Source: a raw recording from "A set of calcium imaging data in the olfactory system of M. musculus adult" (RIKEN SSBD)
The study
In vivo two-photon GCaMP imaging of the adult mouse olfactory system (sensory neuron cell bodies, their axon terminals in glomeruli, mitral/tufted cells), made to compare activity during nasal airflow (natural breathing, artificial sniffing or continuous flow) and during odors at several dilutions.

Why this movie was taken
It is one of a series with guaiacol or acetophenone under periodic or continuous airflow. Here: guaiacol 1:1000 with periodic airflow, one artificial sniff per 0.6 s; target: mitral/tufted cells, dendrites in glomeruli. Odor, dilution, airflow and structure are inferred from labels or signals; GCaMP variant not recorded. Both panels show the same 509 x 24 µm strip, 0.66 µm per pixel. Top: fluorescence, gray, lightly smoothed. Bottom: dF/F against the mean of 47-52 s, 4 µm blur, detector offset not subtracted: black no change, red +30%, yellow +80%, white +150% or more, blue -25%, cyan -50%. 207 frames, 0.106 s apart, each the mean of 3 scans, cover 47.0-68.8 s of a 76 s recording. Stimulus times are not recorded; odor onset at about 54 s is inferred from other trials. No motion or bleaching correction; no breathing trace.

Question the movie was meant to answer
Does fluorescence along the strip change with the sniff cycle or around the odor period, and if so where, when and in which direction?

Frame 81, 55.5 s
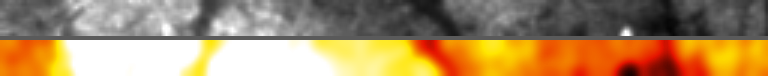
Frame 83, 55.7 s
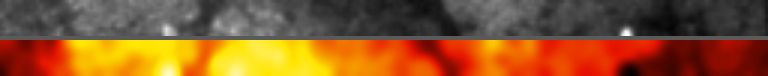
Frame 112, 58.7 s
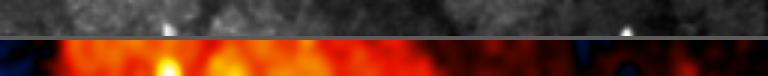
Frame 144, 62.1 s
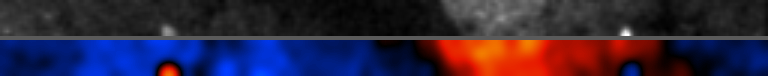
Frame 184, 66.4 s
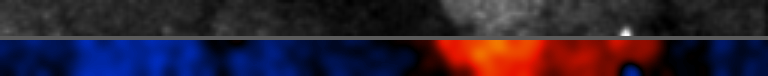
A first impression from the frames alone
At odor end the airflow-preferring domain undershoots, skips a sniff, then rebuilds its peaks over successive sniffs. Seen: at 60.7 s this domain is already clearly below its mean while left-half dendrites are still raised, with a sharp division at the glomerular border. It sinks to about -30%, misses the peak due near 60.8 s, then peaks at about +30% (61.4 s) and +60% (62.0 s), and is at least as high at 62.6-63.2 s. Inference: a stepwise build-up after a silent gap fits decaying inhibition, facilitation or recovery of adapted axons better than a single rebound spike burst. A valve-switch disturbance that weakens one sniff could explain the skipped peak, but not easily the later growth in only one domain.

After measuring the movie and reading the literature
After odor, airflow-responsive dendrites pause, then over-respond
In all four pulsed-air recordings of one mouse olfactory-bulb field, dendrites that normally pulse with each artificial sniff of plain air gave no response to the first one or two sniffs after an odor ended, then settled at pulses about twice their earlier size until the files ended, while most neighbouring dendrites did not.

Two limits first. No pressure trace exists, so the strength of each air pulse is unknown, and all six movies show one field. What follows is repeatable there, not shown to be general, and its cause is untested.

Dendrites right of the middle pulse with each artificial sniff of plain air and also respond to odor. The first reader saw them undershoot at odor end, miss a sniff and rebuild. That is correct. The sniff clock, fitted before and after odor, places a sniff near 60.85 s. The domain does not respond (0 of 32 blocks, in each of four movies), sinks to -34%, then peaks at +31, +61, +63 and +68%. Movement, clipping and frame averaging do not account for it.

Two corrections. In guaiacol most rebuilding is one step, from the first to the second returning sniff. And the response overshoots: it plateaus at 1.7-2.1 times its pre-odor size in 4 of 4 pulsed-air movies, in 13 of 13 blocks of the domain, and stays there to the end of the file. Other regions stay at 0.46-1.06 times.

Acetophenone nearly silences the domain for a second sniff, in 2 of 2 movies, whereas guaiacol does so in 0 of 2. At that second sniff the right-edge dendrites, barely driven by acetophenone, respond normally in 16 of 16 blocks, so air was arriving. With continuous air the domain still undershoots to -23% and is half recovered at 63.2-63.4 s, so suppression and recovery need no sniffs.

Several measurements count against a simple account. At the first missed sniff, the only one missed in the main movie, the right edge is also below normal (1 of 32 blocks reaches its smallest pre-odor sniff, over both odors), so a weak pulse at the valve switch may cause that miss. Strongly acetophenone-driven dendrites on the left respond fully at 61.45 s, so the pause does not simply track odor strength. Recovery in continuous air is slower than in pulsed air.

My reading, inferred: an after-effect of odor, either inhibition or adapted sensory input, suppresses this domain and lifts over one to two seconds, sampled by sniffs as steps. This keeps two of the reader's options and disfavours sniff-by-sniff facilitation. Dendrites alone cannot separate the two. The doubled plateau needs something more: a neural gain change, or a changed air stream to which this domain is specially sensitive.

Suppression and activation after odor in mouse glomeruli are published (PMC13066794). The sniff-resolved loss followed by doubled plain-air responses is what remains new in what I read; the likely source paper was not readable.

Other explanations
- Weak or missing air pulse at valve switch. Could explain the miss at 60.85 s (about 40% as main cause of that one miss; G blocks are sub-normal). Cannot explain the acetophenone miss at 61.45 s (16 of 16 G blocks normal) or the enlargement confined to one domain. As sole cause of everything: about 7%.
- Lasting change in the air stream (flow, humidity, line) making later sniffs stronger. For: needs pulsed air, stable to 68.6 s. Against: A, B, C, D, G stay at 0.46-1.06x. This domain may be unusually flow-sensitive. About 30% for the enlarged plateau; untestable without pressure.
- Lingering odor. For: B stays raised after acetophenone (+6 to +9%) and E is odor-driven. Against: after guaiacol, odor-driven B, C, D fall below baseline with smaller sniffs. About 20% for the plateau or the slower acetophenone recovery.
- Facilitation by sniff count. Against: the two odors differ at the same sniff number. About 10%.
- Indicator decay hiding a response. Against: kernel fit gives inputs 0.00-0.12 at 60.85 s (coarse, residual 0.07-0.10). Under 5%.
- Movement, bleaching, averaging or display. Under 3%.

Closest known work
- PMC13066794 (opened; iScience 2026), the nearest. Same: mouse M/T glomerular dendrites with GCaMP6f, acetophenone among the odors; ON-responding glomeruli are suppressed after odor offset, others become active, effects last seconds. Differs: the passages I read have no sniff-resolved analysis, and its OFF-active glomeruli are those suppressed during odor. Left as new: in one ON-responding domain, lost responses to individual plain-air sniffs followed by about doubled ones.
- Patterson et al. 2013 PNAS, odor afterimage: citation only, not opened.
- PMC3578271 (opened): OFF responses of juxtaglomerular cells; no sniff-by-sniff loss and enhancement in the passages read.
- PMC3610170 (opened): sniff-locked M/T glomerular calcium in mice; apparent offset responses can come from changed sniffing, a warning. Here the sniff period and phase are constant, but its strength is unrecorded.
- PMC6397952 (opened): M/T sensitivity to concentration change between sniffs; related history dependence.
- PMC7378796 (opened): sniff-locking of sensory and M/T neurons; no after-odor match in passages read.
- PMC5719977, PMC3027679, PMC4672005 (opened): keyword passages only; no match.

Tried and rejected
- Gray-panel dF/F is about twice the colour-panel value because of display offset (slope 0.49-0.53); offset-free amplitude ratios were used as a cross-check.
- Clock slip at odor end: rejected; in all four movies' fits pre- and post-odor phases agree where printed (112, 111, 108).
- Missing air pulse as cause of everything: rejected from G at 61.45 s; not rejected for 60.85 s.
- 'The pause length follows each region's odor drive', my own earlier reading: withdrawn, B in acetophenone contradicts it.
- Pure sniff-number build-up: disfavoured.
- Block ratios in continuous air are noise because there is no sniff signal there (2 and 4 of 13 exceed 1.3 inside, 9 of 50 outside); mean level was used instead.
- One title/author search for the source paper failed.

